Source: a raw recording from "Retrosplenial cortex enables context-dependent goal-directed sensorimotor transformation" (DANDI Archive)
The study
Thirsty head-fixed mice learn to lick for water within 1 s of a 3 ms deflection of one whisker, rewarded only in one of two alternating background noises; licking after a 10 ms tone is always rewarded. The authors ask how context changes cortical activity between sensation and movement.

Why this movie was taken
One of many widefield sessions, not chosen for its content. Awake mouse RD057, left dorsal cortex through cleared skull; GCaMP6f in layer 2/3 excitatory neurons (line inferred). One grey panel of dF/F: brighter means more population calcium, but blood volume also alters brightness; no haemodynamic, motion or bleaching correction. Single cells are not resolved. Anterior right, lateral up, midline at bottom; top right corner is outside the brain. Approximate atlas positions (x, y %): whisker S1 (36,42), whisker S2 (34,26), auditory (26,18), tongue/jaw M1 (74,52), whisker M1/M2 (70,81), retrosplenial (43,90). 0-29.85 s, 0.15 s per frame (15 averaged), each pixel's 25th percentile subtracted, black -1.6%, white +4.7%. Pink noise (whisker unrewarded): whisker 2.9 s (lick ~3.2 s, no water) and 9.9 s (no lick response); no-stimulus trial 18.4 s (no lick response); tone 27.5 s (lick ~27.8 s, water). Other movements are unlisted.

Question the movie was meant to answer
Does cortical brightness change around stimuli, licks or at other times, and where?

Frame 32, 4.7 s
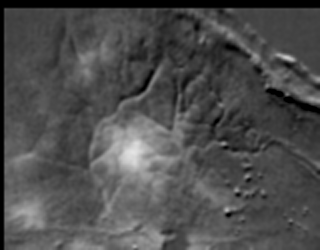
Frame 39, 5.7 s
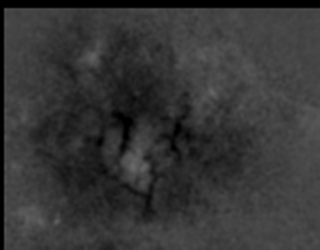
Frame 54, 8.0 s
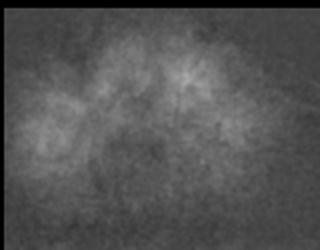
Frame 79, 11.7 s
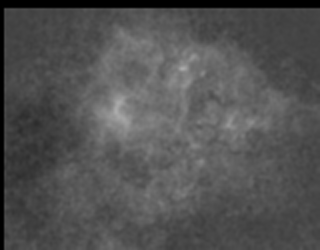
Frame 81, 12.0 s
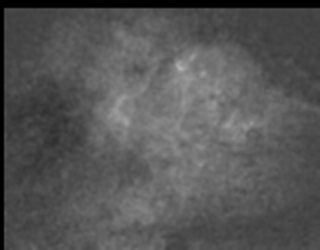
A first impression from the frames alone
Trunk/hindlimb activity accompanies brain displacement in the same direction, hinting at an abdominal or postural contraction. Seen: the two strongest displacement episodes (about 3.8-5.2 s and 23.4-25.5 s) coincide with the two strongest trunk/hindlimb foci. At 4.2, 4.7 and 25.2 s the curved vessel and window margin show bright and dark edges of similar polarity, so the brain appears to shift the same way each time. The burst at 12.2-12.9 s has a weaker trunk focus and weak edges. The focus outlasts the edges at 5.1-5.6 s, so it is not simply a motion artefact. Inference: one body action, such as abdominal bracing, a posture change or stepping, may both push the brain and excite trunk cortex. The displacement could then serve as a hidden behavioural record. The weak trunk rise at 28.5 s, with little displacement, limits the idea.

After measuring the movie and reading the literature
Head shifts accompany trunk-area activity; reverse often fails
In two mice, 6 of 7 small sideways shifts of the picture came with bright activity in a body-related patch of cortex, but only 6 of 13 such activity bursts came with a shift, and the skull-window margin moved with the brain, so this looks like ordinary pushing against the head-holder, although no body recording was available to test that.

The tests this idea needs most, body video, abdominal EMG, load cells, a touch map and registration of raw frames, could not be run. What follows concerns timing and geometry only; the body action is inferred.

A head-fixed mouse can still push, brace and step, and the camera sees this as a small shift of the picture. The two clearest shifts in this clip coincide with the two strongest bursts in a patch between whisker and retrosplenial cortex, probably trunk/hindlimb or parietal cortex. The shifts have the same direction (template r=0.98), and the patch stands out most then (focal index 3.1 and 2.5, against 1.3 and 1.4 in two bursts with little shift).

Counting events in the two GCaMP movies with a usable signed template, 6 of 7 displacement events carry a focal burst, but only 6 of 13 focal bursts carry displacement. The strongest burst in mouse RD056 has none in that direction. Thresholds were chosen after viewing. So a shift usually implies trunk-area activity here, not the reverse. Nor is the link specific: retrosplenial and whisker-motor cortex follow edge strength as well as, or better than, the trunk patch in RD057's two sessions.

The shift does not by itself create the patch. A GFP mouse with equally strong edges has no focal burst in 3 of 3 displacement events, and the template is nearly flat inside the patch. Blood-related darkening of the surround does exaggerate the patch late in each episode. Timing is no proof of order: onsets fall at 3.15-3.45 s and all at 23.40 s, and the second trunk plateau is clipped in the display. Still, the largest shift, at 25.2 s, comes as trunk brightness collapses.

The proposed mechanism needs correcting. If the brain alone slid inside the skull, the window margin should stay still. It moves with the vessels: centre-margin r is 0.984, 0.905 and 0.991 in the three movies tested. I infer that the head and implant shift relative to the camera. A smaller proportional brain movement remains possible, and RD039, with weak edges, was unclear. Constant direction across sessions was not shown.

The source paper tracks only the face and, in passages read, does not discuss this. The nearest opened work shows head-fixed mice continually pushing on load cells in ways tied to neural firing; another links filmed hindlimb movement to hindlimb cortex in widefield imaging. Left as new is only the use of image shift as an incomplete marker of such effort. I hold body effort at about 60%, a broad lick or movement state at 25%. The practical lesson is to register such recordings and keep the shift as a covariate.

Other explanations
1. Lick or general movement state, trunk being one part of a broad activation: about 25%. For: RD056 and file 858 shifts occur in lick trials with wide activation; other areas match trunk. Against: main tjM1 r=0.03 vs trunk 0.51; 23.4-25.5 s has no listed trial (licks outside trials are unlisted); the 12.2 s burst and the 3.15 s lick burst have little shift.
2. Abdominal pressure moving the brain inside the skull as main source of the shift: about 5%. Against: margin and surface marks move with vessels. Abdominal bracing that moves the whole head is not distinguishable from other effort.
3. Motion or focus artefact creating the focus: about 3%. For: template mean in ROI is slightly positive, 0.06-0.08%. Against: foci of 2.5-3.5% and 7 of 13 without same-direction shift; GFP 0 of 3.
4. Blood volume alone: about 4%. It darkens the surround (frames 36, 171) and so inflates the focal index late in episodes.
5. Chance overlap: about 3% with two main events in this movie.

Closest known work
Nearest, PMC7076082 (opened by keyword): load cells show head-fixed mice make direction-specific head and body pushes around licking, correlated with VTA firing. Same: hidden effort at the head mount tracks neural activity. Different: force, not image shift; VTA, not cortex.
PMC7332290 (opened by keyword): widefield GCaMP with body video in a licking task; hindlimb and tongue movement covary with hindlimb and ALM signals. Different: displacement not used.
PMC8285666 (opened by keyword): whisker-to-lick widefield; delay rise includes PPC and limb/trunk areas, tdTomato control. Different: no displacement.
PMC9671502 (opened by keyword): widefield activity decodes spontaneous body movements in advance.
PMC7318612 (abstract only): behaviour-linked z-motion artefacts and their correction.
What is left: image displacement itself as readout of trunk-cortex-related effort, seen in two mice and incomplete. An abdomen-driven brain-motion paper is a memory lead only, not found in three searches.

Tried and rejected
- My earlier reading that trunk leads the shift by about 1 s is withdrawn as an onset claim: onsets coincide at 23.40 s and the trunk plateau is clipped. Only the different peak and decay times remain.
- Unsigned edge texture also follows bright vessels and activity; used only for the cross-movie correlations.
- Trunk values printed in a check are mis-scaled (file overwritten by a parallel call); only its correlations are used.
- Main template did not match the same mouse's other session (r -0.33 to +0.31), so same direction across sessions was not shown; edges there are weak.
- RD039 margin and centre did not move as one (r 0.55), against a whole-head shift there, but its edges are weak and mixed with activity.
- PB194 gave no usable common displacement pattern (pairwise r 0.13), so it tests only the absence of a focus.
- Raw-frame registration and shift in pixels: not possible from dF/F.
- Processing: 0.15 s averaging limits timing to a frame; percentile subtraction sets offsets, not events; clipping truncates bright peaks. None would produce edges only in two episodes or an isolated focus, but dF/F turns any shift into edges.

